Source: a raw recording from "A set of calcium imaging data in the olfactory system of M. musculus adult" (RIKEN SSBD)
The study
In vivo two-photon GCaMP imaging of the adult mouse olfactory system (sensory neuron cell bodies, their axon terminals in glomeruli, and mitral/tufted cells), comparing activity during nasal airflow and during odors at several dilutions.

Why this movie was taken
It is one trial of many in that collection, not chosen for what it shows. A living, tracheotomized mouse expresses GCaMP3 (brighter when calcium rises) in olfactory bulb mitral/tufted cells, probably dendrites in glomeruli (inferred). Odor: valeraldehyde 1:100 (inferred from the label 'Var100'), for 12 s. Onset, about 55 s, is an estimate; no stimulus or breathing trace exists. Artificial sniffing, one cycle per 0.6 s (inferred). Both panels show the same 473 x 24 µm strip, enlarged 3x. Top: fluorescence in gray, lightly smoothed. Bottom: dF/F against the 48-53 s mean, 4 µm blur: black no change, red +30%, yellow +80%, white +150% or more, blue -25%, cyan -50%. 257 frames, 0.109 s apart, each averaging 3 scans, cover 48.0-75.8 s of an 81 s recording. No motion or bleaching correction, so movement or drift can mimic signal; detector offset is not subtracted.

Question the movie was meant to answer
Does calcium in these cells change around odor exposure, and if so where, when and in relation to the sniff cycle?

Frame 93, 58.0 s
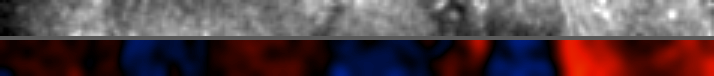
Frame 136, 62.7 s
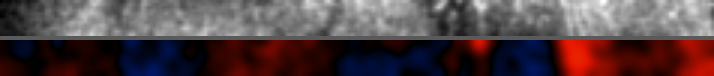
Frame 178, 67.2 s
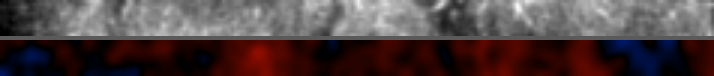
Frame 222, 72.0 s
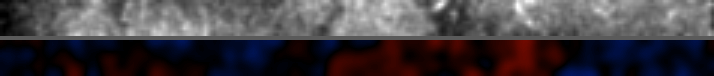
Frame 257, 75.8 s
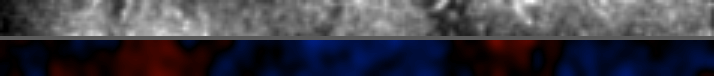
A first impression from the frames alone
After the odor, the map looks like a faint negative of the odor response. From about 68.6 s the two domains suppressed during odor (patch beside the cleft, dim neighbor) sit at or above their pre-odor mean. The domains excited by odor (responding end, and the phasic neuropil between cleft patch and central domain) sit at or below theirs through most sampled frames (69.4, 71.0, 73.4, 75.8 s). The change of sign falls at the same sharp borders seen during odor. The notes treated the low responder and the raised neighbor separately and favored bleaching or drift for the first. A matched sign reversal, domain by domain, is not what uniform bleaching predicts. One possibility is a push-pull aftereffect: excited glomeruli are left with lower tonic drive (axon adaptation, presynaptic inhibition) while suppressed ones are released. The central domain complicates this, because it also dips without having been strongly excited, and focus drift could add a spatial pattern.

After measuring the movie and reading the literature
Odor-silenced patches overshoot after odor ends
In four of four trials of one odor in one field of view, the two patches of the smell center that the odor had quieted became brighter than before for several seconds once it stopped, while the patches it had excited fell by no more than an area the odor barely touched.

Missing first: no blank trial, other odor, axial focus control, stimulus trace or airflow trace was available. All four movies share one field and one odor, so nothing here tells whether the aftereffect follows the odor map in general, and the mechanism is untested.

In this strip of olfactory bulb an odor excites some domains and quiets two, a patch beside the cleft and a dim neighbor of the responding end. The first reader saw the map become a faint negative of itself after odor. Half of that holds.

The quieted half is solid. In 8 of 8 domain-trials the signal goes from 4-8% below baseline during odor to 4-12% above it at 68.5-70.9 s, crossing baseline within a few tenths of a second of the collapse of the excited band. The dim neighbor exceeds every pre-odor sniff in all 12 later sniffs of all four trials; the cleft patch is weaker, 9, 10, 4 and 11 of 12. Post maps agree between trials at r = 0.94-0.98. In-plane motion fails as a cause: a half-pixel vertical shift would move the two domains in opposite directions, and measured post-odor vertical shifts are at most about 0.16 pixel. Odor-timed motion does exist, up to 0.68 pixel sideways in trial 18, so a small axial jump is not excluded. Blur, frame averaging and color display cannot reverse the sign.

The excited half does not hold as described. Excited domains end 1-4% below baseline, but the hardly excited central domain ends 3-5% below, and the dip is unrelated to excitation (r = -0.09 outside suppressed regions; hot minus central +0.1 to +1.6%). The left edge and right mid show no consistent change. So this is an offset rebound of two domains on a small, broad lowering of unknown cause, not a negative afterimage.

During odor the sniff-locked ripple of the quieted domains drops from 3.3-4.2 to 0.8-1.6%, then returns, while the rhythm stays at 1.66-1.67 Hz. I infer that odor removed airflow-driven or basal drive and that its release, or rebound in tufted or mitral cells, gives the overshoot; the movies cannot separate these.

Rebound after odor inhibition is known: PMC3578271 reports it in 4 of 7 inhibited juxtaglomerular neurons, and PMC8127944 takes it as given for tufted cells. PMC8059884 ties M/T suppression to reduced glutamate input. What is left as new is a repeatable, domain-wide, seconds-long and one-sided version. The likely source paper (Iwata et al. 2017) could not be read and may plot it.

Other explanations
1. Whole-map push-pull aftereffect (first reader). Suppressed half shown, excited half against it (0 of 4 trials graded). About 10%.

2. In-plane motion. Tested and rejected: wrong sign pattern and too small; shift, blur and brightness regression explains 7-18% of the gray change. About 2%.

3. Axial focus change at odor offset. Not directly testable; offset locking and the same map in 4 trials argue against slow drift, a 1-pixel blur gives under 0.5%, but a reproducible axial jump is not excluded. About 5%.

4. Bleaching. Cannot make an overshoot. May contribute to the flat dip, whose cause is unknown; pre-odor slopes are of mixed sign.

5. Baseline choice. A noisy 48-53 s baseline pushes odor and post the same way, so it opposes a sign reversal. Under 2%.

6. A change in sniffing at odor offset. Rhythm is 1.660-1.672 Hz before, during and after in all trials; airflow amplitude is unrecorded. The central domain's sniff modulation falls slightly (8.0-8.3 to 7.2-7.4%). About 3%.

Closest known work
Nearest, opened as passages: PMC3578271 (Homma et al. 2013). Same: odor-inhibited bulb neurons in vivo resume at once after odor, and in 4 of 7 firing rebounds above the prestimulus level. Differs: single juxtaglomerular neurons, short pulses, variable rebound; no M/T domains, no map. Left as new here: rebound confined to two whole suppressed domains, lasting seconds, repeating in 4 of 4 trials, without a graded counterpart in excited domains.

PMC8059884 (passages): M/T suppression nearly always accompanied by reduced glutamate input; cites mitral rebound discharge (Balu and Strowbridge 2007) only as a reference in what I saw.
PMC8127944 (passages): states, citing Cavarretta 2018, that inhibition induces excitatory rebound in tufted cells. Not a map.
PMC11908152 (passages): excited and suppressed M/T glomeruli in one field, repeatable by trial; no rebound in passages returned.
PMC13116878 (passages): basal glomerular activity, partly airflow-driven, permits odor-inhibited glomeruli; no rebound in passages returned.
PMC3610170 (passages): apparent offset responses in awake mice can follow sniff bursts; the rhythm here is constant.
PMC6597857, PMC7335155, PMC7378796 (passages): no rebound found. PMC4219419, PMC8275716: no match to the words searched.
Lead from memory, not found by search 15: Patterson, Lagier and Carleton 2013 on odor afterimages in the bulb.

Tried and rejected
Against or weakening:
- Whole-map anticorrelation is weak evidence: circular-shift null fraction 0.065 at r = -0.45; pre-odor half-difference maps correlate with the odor map at -0.23 to +0.64. I rely on domain and sniff counts.
- The left edge has no consistent post change; right mid likewise. The dip is thus not strictly uniform.
- Right mid shows +15% at 67.5-68.4 s in trial 18 and +8% in trial 17, a late tail on the excited side, not a prompt undershoot.
- In trial 17 excited domains barely dip (hot -1.0, phasic -1.5%).
- Post modulation by sniff falls in phasic and hot domains.
- No consistent sniff-phase shift in suppressed domains.

Display and averaging: each frame averages 3 scans, dF/F is blurred by 4 µm, clipped to a color scale, and detector offset is not subtracted. These change size and edge position and can spread signal about 4 µm (the hotspot), but cannot reverse sign between epochs; domains are 9-15 µm or wider in samples used, both row halves agree, and the gray panel agrees in sign. Its percentages are inflated by display black level and not used. The excerpt ends at 75.8 s of 81 s, so full decay is unseen; 3-scan averaging limits timing to about 0.1 s.

Withdrawn from my first draft: that resting fluorescence was regained between trials (gray baselines differ).

